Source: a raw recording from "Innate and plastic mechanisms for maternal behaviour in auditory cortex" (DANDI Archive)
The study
Mouse pups away from the nest emit ultrasonic distress calls, and virgin females can learn to retrieve them while co-housed with a mother and litter. The authors imaged calcium in excitatory or inhibitory neurons of female auditory cortex during pure tones, pup calls and tempo-morphed calls, asking how much call sensitivity is innate and how experience and oxytocin shape it.

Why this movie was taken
It is one of many recordings at set stages of co-housing (naive, first retrieval, 24 h later). Mouse NV41 (C57BL/6), a co-housed virgin, was imaged in vivo 24 h after first retrieving. Calls with changed inter-syllable intervals were played; sound times are not stored. The session name contains '61f', listed in the notes as a prototype call. One grey two-photon panel shows a calcium indicator (type not recorded) in inhibitory neurons; cells brighten as calcium rises with firing. The excerpt covers raw frames 260-493 of 1200: 230 frames, about 0.26 s apart, 0-58.62 s on the clip clock. A 5-frame (1.3 s) running mean and spatial smoothing blur brief events; flickering grain is photon noise. Motion and bleaching are uncorrected, contrast is fixed, scale is unknown, and the view may be rotated or mirrored. It was not chosen for its content and may be uneventful.

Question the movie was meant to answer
Does calcium in individual inhibitory neurons change during playback of tempo-morphed calls at this stage, and if so in which cells and when?

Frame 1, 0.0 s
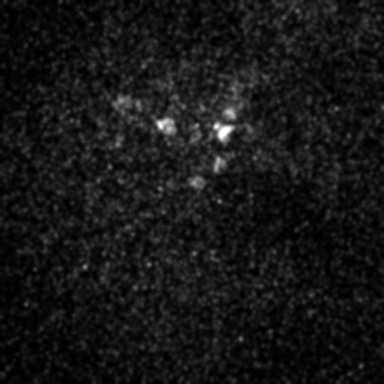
The cells here are inhibitory neurons in the auditory cortex of a virgin female mouse, one day after she first retrieved a pup. In cortex generally, such neurons are a minority that release GABA onto excitatory cells and one another, shaping how strongly and how precisely in time the circuit follows sound. When they fire, calcium enters through voltage-gated channels and the indicator brightens, then fades over hundreds of milliseconds or longer as calcium is cleared. Pup calls come as rhythmic syllables, so changing the inter-syllable interval probes whether these cells respond only near the natural tempo or across a wider range, tuning that co-housing might alter.

At this moment a loose cluster of about half a dozen cell bodies stands out from the dim, noisy tissue. The brightest sits beside a small bright spot, perhaps a process or a second cell, with a moderately bright soma close by; another bright soma lies apart from this group, and fainter ones lie around them. The sparse labelling fits an inhibitory population, though silent cells could be hidden in the noise. One frame cannot separate firing from high resting calcium, strong indicator expression or better focus, so this is only the baseline for later changes.

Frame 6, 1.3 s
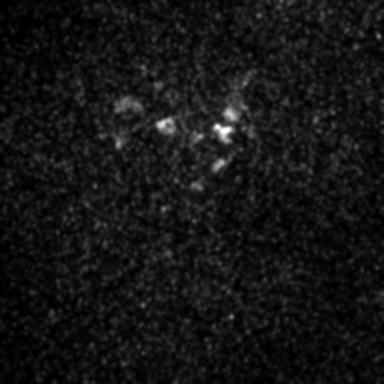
The inhibitory neurons show no clear firing response in this first second. The soma just beside the brightest cell gains some signal and the faint cells on the far side of the isolated bright soma become clearer, while the brightest cell looks more forked and the outlying soma farthest below it fades. None of these changes exceeds what sparse photons, averaged over 1.3 s, would produce in cells that are not changing at all, and sideways tissue movement stays well under a tenth of a soma's width. A small calcium rise in the neighbouring soma remains possible, but nothing here requires one.

The isolated bright soma shows a dark centre within a bright rim, clearest near 0.8 s. This fits an indicator kept in the cytoplasm and out of the nucleus, as is common in healthy expressing neurons, so the ring itself is not a sign of activity. The brightest cell's small adjoining spot now looks joined to it, which favours a process, though a touching second cell is not excluded.

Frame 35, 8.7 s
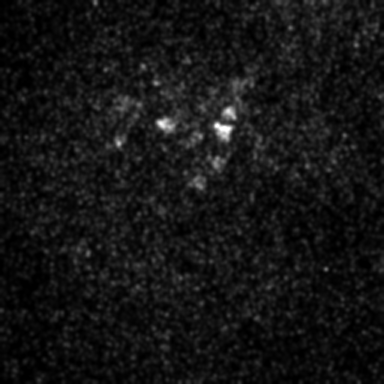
One inhibitory neuron, the faint cell between the isolated bright soma and the brightest cell, probably fired a brief burst. It starts to rise at about 1.5 s, reaches nearly the level of the brightest cell at 2.6 s, falls most of the way back by about 4 s, and is dim again from about 6 s. A small second bump near 5.1-5.4 s is only just above the noise. The cells around it keep their positions and change no more than noise would make them, so a focal shift is a poor explanation. The fast rise and quick fall fit calcium entering during spikes and then being pumped out and buffered, though the averaging hides the true onset and spike number. Without sound times, this could be a call response or spontaneous firing.

The brightest cell and its neighbour stay bright throughout, which suggests high resting calcium, sustained firing or strong expression. The elongated soma below them starts brighter and dims over the first few seconds, then partly returns by 8.7 s, too weakly to name a cause.

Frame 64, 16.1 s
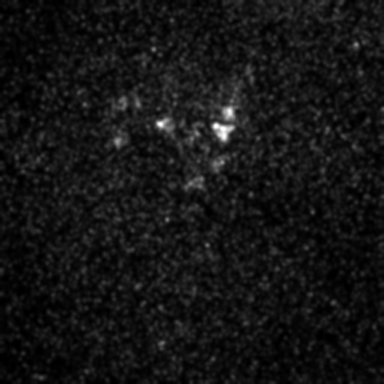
No inhibitory neuron shows a clear new calcium transient over these seven seconds. The cell that probably fired near 2.6 s stays faint throughout, so its burst was isolated so far and does not recur at an obvious rhythm. If calls played in this interval, they drove no calcium rise here large enough to see; sparse spikes could still be lost in the noise and averaging.

The small outlying cell beyond the isolated soma is the only weak candidate. It is near its dimmest at 10.2 s, gains signal to about 13 s and holds most of it to about 15 s. Low-rate firing could raise it this slowly, but the change lies at the edge of the noise. The brightest cell and its neighbour remain bright without a rise and decay, which favours high resting calcium or strong expression over a response to one sound, though steady firing would look similar. The isolated soma dims at 13.6 s and recovers by 14.8 s, by no more than photon noise allows, so it does not show release from or onset of inhibition.

The spot beside the brightest cell looks round and nearly separate at 10.0 and 12.3 s, so my earlier preference for a process is weaker; it could be a second cell.

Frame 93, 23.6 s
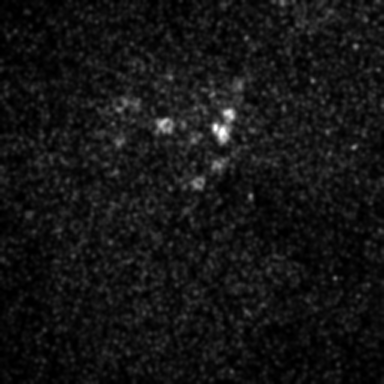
The small outlying inhibitory neuron beyond the isolated soma probably raises its calcium for several seconds. It is dim at 16.4 s, climbs from about 17.4 s to a peak near 19.3 s at roughly 1.8 times its usual signal, stays raised to about 22.5 s, and is nearly lost again by 23.6 s. Firing at a low rate over several seconds could hold calcium up like this, with clearance dimming the cell once firing stops. The rise is slower and longer than the faint cell's burst. No neighbouring soma changes beyond noise while it is high, and the tissue hardly moves sideways, which speaks against a general focal shift, although a tilt affecting only this cell cannot be ruled out. The clearer rims around the isolated and lowest somata at 23.6 s are within what noise can draw.

The neuron that probably burst near 2.6 s stays faint, so its burst still has not recurred. The brightest cell and its neighbour remain bright without a clear transient, again favouring a high baseline. No shared rise across the group suggests a common drive from sound, although sparse or brief responses could be missed.

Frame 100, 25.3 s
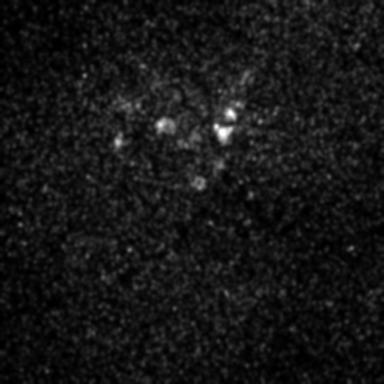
The small outlying inhibitory neuron beyond the isolated soma regains some signal, but too little to count as renewed firing. It stays faint until about 24.6 s and is compact and a little above its usual level by 25.3 s, far short of its rise near 19 s. A few spikes letting calcium in could produce this, and the averaging would stretch a faster onset into such a ramp, but photon noise alone gives changes of this size. Without sound times, neither of its rises can be tied to a call.

The other cells give no sign of a common response. The isolated soma loses its dark centre and looks like a filled cap, the elongated soma below the brightest cell dims slightly, and the lowest soma keeps its rim. Such changes of outline are expected from noise in dim cells that are not firing. Whether the outlying cell's signal keeps rising or holds will help separate firing from noise.

The neuron that probably burst near 2.6 s stays faint.

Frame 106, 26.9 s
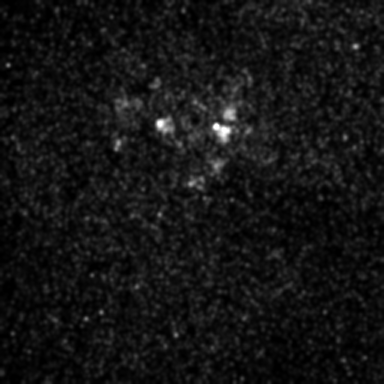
A faint patch just beyond the brightest inhibitory neuron, on the side away from the isolated soma, gives the clearest calcium candidate here. It is barely visible at 25.1 s, then rises to a small distinct spot by 26.1-26.6 s, at more than twice its usual signal. A dim cell or process that fires briefly could do this, though its small size leaves its identity open.

The small round spot touching the brightest neuron also strengthens, from a low point near 25.1 s to very bright at 26.6-26.9 s, while the adjoining soma body does not rise with it. Firing of a small second cell, or calcium confined to a process, is possible, but a bright, tiny spot fluctuates this much from photon noise alone. The same applies to the bright edge of the isolated soma, the dimming of the brightest cell's neighbour and the broken ring of the lowest soma.

The small outlying neuron stays fairly bright to about 26.4 s, then dims and splits in outline by 26.9 s, so this brief gain in signal gives no firm evidence of firing. The cell that probably burst near 2.6 s stays faint.

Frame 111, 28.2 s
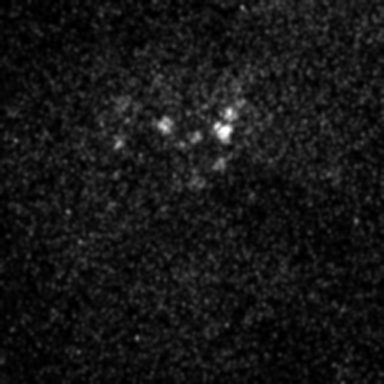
The faint inhibitory neuron between the isolated soma and the brightest cell may be starting to fire again. It is hard to find until 27.4 s, then gains signal from 27.6 s and is a small, distinct patch by 28.2 s. It lies where the probable burst occurred near 2.6 s, but this rise is far weaker and not yet beyond the noise, so it would reflect only a few spikes if it is real.

The patch just beyond the brightest neuron loses its signal by 27.6-28.2 s, as calcium clearance after a brief episode of firing would predict. The spot touching the brightest neuron stays very bright to about 27.4 s, then dims towards its neighbour's level, and the bright edge of the isolated soma fades just before it. Both changes lasted roughly the length of the running mean, so one noisy raw frame could explain them and neither is good evidence of firing.

The lowest soma dims while the small outlying cell becomes compact again; both changes are small enough to be noise.

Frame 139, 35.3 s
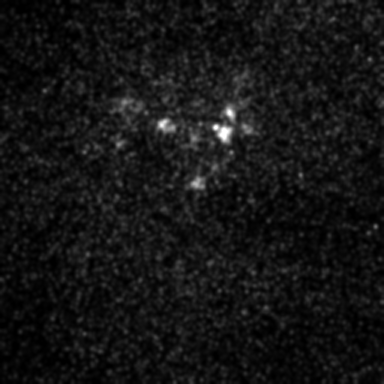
The faint inhibitory neuron between the isolated soma and the brightest cell probably fired again around 33-34 s. The rise that seemed to start at 28.2 s peaks at about 28.9 s just above the noise and is gone by 30.5 s. The cell then builds from about 32 s, is a compact patch at 32.8-34.6 s and has fallen back by 35.3 s. Its peak increase is a little under half that of the burst near 2.6 s, and its rise is slower, as a few spikes spread over a second or two would give. The small outlying cell sharpens only slightly over the same period, within the noise, and the bright somata do not change, so a focal shift is not needed.

The patch just beyond the brightest cell brightens briefly at 28.9-29.4 s, close to the faint cell's small rise, and again at 35.3 s, perhaps another cell near the focal plane that fires at times. The lowest soma brightens modestly near 33.0 s and more strongly at 35.3 s, where it clearly exceeds the noise, so its calcium may be starting to rise as the interval ends.

The spot touching the brightest neuron keeps a high signal with fluctuations no larger than noise, favouring high baseline signal over brief firing.

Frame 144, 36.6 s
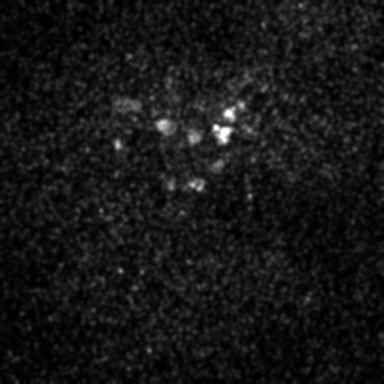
Several dim inhibitory neurons raise their signal within about a second of one another, the first sign of a shared calcium rise in this group. The lowest soma and the patch just beyond the brightest cell lead from about 35.2 s. The faint neuron between the isolated soma and the brightest cell, a spot just beyond the brightest cell's neighbour and a spot beside the lowest soma follow at about 36.1-36.3 s. By 36.6 s all five stand above the noise together. The lowest soma reaches almost twice its usual signal, and the faint neuron's increase is still less than half that of the burst near 2.6 s.

A shared input, such as a call or a change in arousal, could drive these cells together, with different delays or thresholds staggering them. The brightest cell, its adjoining spot, its neighbour and the isolated soma do not change beyond noise, and the tissue shifts sideways by only a small fraction of a soma. This argues against a simple focal shift, which should alter those somata too, but a small tilt or change in depth that brings dim cells into focus is not excluded. The ring in the lowest soma is no more than noise could draw. The small outlying cell gains a little, and the elongated soma refills after a brief dip near 35.6 s. Without sound times, the cause cannot be named.

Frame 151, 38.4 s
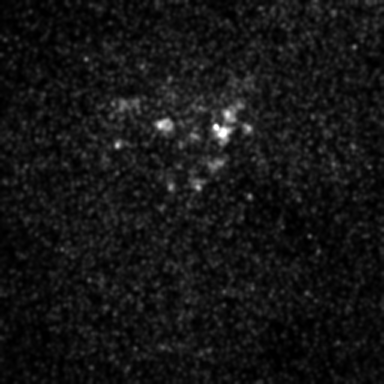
The shared rise among the dim inhibitory neurons continues, but the cells peak and fall at different times. The lowest soma fades first, from 36.6 s, and the faint neuron between the isolated soma and the brightest cell loses its signal steadily, from its peak at about 36.6-36.9 s to its usual level by 38.4 s. This smooth decay is what calcium clearance after a few spikes would give. The spot just beyond the brightest cell's neighbour peaks at about 37.1 s and then fades, while the small outlying cell peaks at about 37.6 s. The patch just beyond the brightest cell and the spot beside the lowest soma reach their highest signal at 38.4 s, after a brief dip in each.

One focal shift should move these cells up or down in step with the tissue, so the staggered peaks make a change in calcium more likely, though tissue moving gradually in depth could still pick out different cells in turn. They also show that this is not one brief, synchronous response. A shared drive lasting a few seconds, or cells passing activity among themselves, could do this. The return of the patch at the place where it brightened earlier supports a real cell there. The bright somata remain steady.

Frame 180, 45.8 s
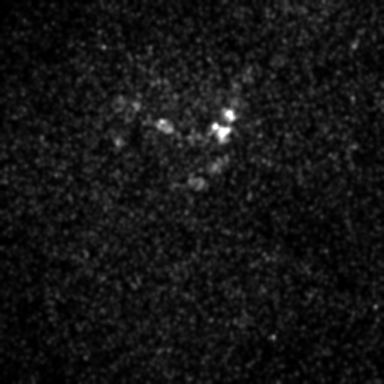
The shared rise among the dim inhibitory neurons ends within about a second, and no neuron shows a convincing new calcium transient after it. The patch just beyond the brightest cell, the spot beside the lowest soma and the spot just beyond the brightest cell's neighbour all fall back by 39.4-39.9 s, and the small outlying cell is dim by then too. Calcium clearance after firing stops could remove the signal this quickly, especially since the averaging blurs each cell's last spikes, so the loss does not by itself point to focus. That they end together, after peaking at different times, fits a drive that was withdrawn from all of them. Tissue drifting back in depth is the main alternative.

The brightest cell's neighbour is stronger at 41.0-42.0 s, weaker at 43.3-44.5 s and bright again at 45.8 s, but these swings are no larger than photon noise gives a steady cell of its brightness. The neuron that probably burst near 2.6 s stays faint. If calls played between about 40 and 46 s, they drove no obvious group response.

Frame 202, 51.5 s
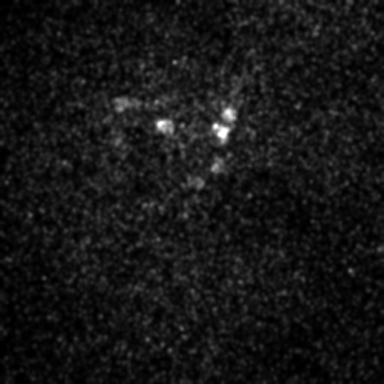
No inhibitory neuron gives a convincing sustained calcium rise over these six seconds. The small outlying neuron beyond the isolated soma dims near 46.6 s, regains its usual level from about 48 to 50.2 s, and dims again by 51.5 s. It looks compact while it is back, but it never approaches its level near 19 s, so low-rate firing is not needed to explain it.

The faint neuron that probably burst near 2.6 s forms a small patch around 48.4 s that just clears the noise, and the patch just beyond the brightest cell is slightly raised at about the same time. A few spikes in each could do this, but both changes are marginal. The isolated soma shows a darker centre around 50 s and a filled cap by 51.5 s. Its outline varies this much from photon noise, so the pairing with the outlying cell supports neither firing nor a focal shift; its total signal is climbing towards the end, however. The brightest cell and its adjoining spot keep their high signal. No clear rise is shared across the group.

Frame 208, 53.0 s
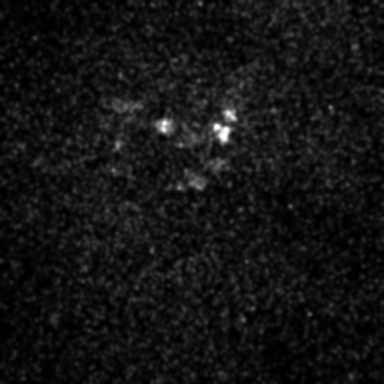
The isolated soma and the elongated soma below the brightest cell brighten together and then fade, a small change that could be calcium but is close to the noise. Both peak at about 52.0-52.2 s, the isolated soma at roughly a third above its usual signal and the elongated one at about half above, and both are falling by 52.7-53.0 s. The broad, faint signal beyond the isolated soma is also raised, peaking slightly earlier. A weak shared input would fit the timing. A slight depth change also would, because these cells were all somewhat brighter in the first second of the recording.

The ring in the lowest soma at 52.2-52.5 s, its later spread and the rounder profile of the isolated soma are no more than noise can draw. The small outlying neuron regains its usual signal within about half a second without exceeding it, and the neuron that probably burst near 2.6 s forms only a weak, diffuse patch. The dim cells that rose together at 36-38 s do not do so again here.

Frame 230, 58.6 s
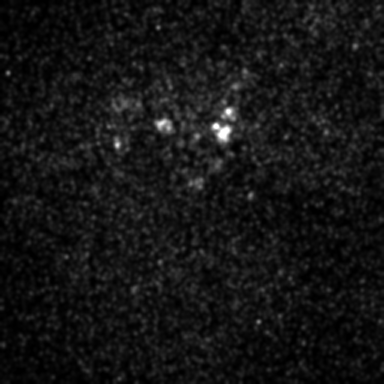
The faint inhibitory neuron between the isolated soma and the brightest cell probably fires again, with its largest calcium rise since the burst near 2.6 s. It gathers from a diffuse patch into a compact soma by 54.0-54.8 s, peaks near 55.0 s at a little under 60% of the first burst's increase, then fades through 56.8 s and is almost lost by 57.9 s. This rise over about a second and slower fall fit a few spikes followed by calcium clearance. The bright somata and the small outlying cell do not follow it beyond noise, so neither a shared input nor a focal shift is needed.

The outlying cell is weak at 54.3 s, then strengthens slowly to a narrow bright spot by 57.9-58.6 s, while the elongated and lowest somata dim slightly. Low-rate firing could explain its ramp, but noise is not excluded.

Over the whole excerpt, one neuron probably fired near 2.6 s, 33-34 s and 55 s, and it also rose near 36.6 s within a staggered rise of several dim cells. The brightest cell's steady signal favours high baseline or expression. Without sound times, none of this shows tempo tuning or an effect of co-housing.

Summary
Inhibitory neurons in auditory cortex release GABA onto excitatory cells and one another, which in cortex generally shapes the strength and timing of sound responses. Their spikes admit calcium, brightening the indicator until the calcium is cleared. Here, the somata kept their places for 58.6 s and the brightest ones stayed steady, while dimmer cells changed. The faint neuron between the isolated soma and the brightest cell probably fired a burst peaking at 2.6 s and mostly gone by about 4 s. It probably fired again at 33-34 s and 54-56 s, at roughly half the first size. Between about 35 and 39 s, that neuron, the lowest soma and three small dim spots rose in a staggered but overlapping way, with the small outlying neuron peaking at 37.6 s. The outlying neuron also rose for several seconds around 17.5-22.5 s. The brightest cell's signal suggests high resting calcium, steady firing or strong expression. Most changes of outline, including rings opening and closing, are no larger than photon noise gives cells that are not changing.

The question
The movie answers this partly. Calcium probably changed in the faint neuron near 2.6, 33-34 and 55 s, and in the small outlying neuron near 19 s. Several dim cells rose together at about 36-38 s, possibly from shared input. The steady bright somata and staggered peaks argue against a simple focal shift, but movement in depth is not excluded. Whether any change followed a morphed call is not answered, because sound times are missing. Averaging and noise could hide brief responses, and inhibitory neurons can give smaller indicator signals than excitatory cells [PMC10060165], so quiet cells are not shown to be unresponsive. One recording cannot show tempo tuning or an effect of co-housing.

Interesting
1. One neuron probably fired at least three times while its bright neighbours did not. Sparse input or a different interneuron subtype could cause this. I am fairly confident of the three rises, unsure of their cause. Faster, motion-corrected imaging with sound times and repeated calls, followed by subtype staining, would test it.

2. Several dim cells rose with different delays at 35-39 s. A call, or movement and arousal, might drive them; movement activates a disinhibitory circuit involving VIP interneurons in auditory cortex [PMC6751373]. Confidence in the rise is moderate and in a neural cause low, because depth was not recorded. A calcium-independent second fluorophore or volumetric imaging would separate focus from calcium; sound times with pupil and running measurements would separate calls from arousal.

3. The brightest cell stayed bright and often looked filled, whereas the isolated soma sometimes showed a dark centre. It could be firing steadily, or overexpressing indicator that has entered its nucleus; in other cortex, nucleus-filled GCaMP neurons respond less [PMC9699699], though the indicator here is unknown. I am confident of the steady signal, but not of nuclear filling, and display saturation could hide both a nucleus and a modest rise. A depth stack and cell-attached recording would distinguish these.

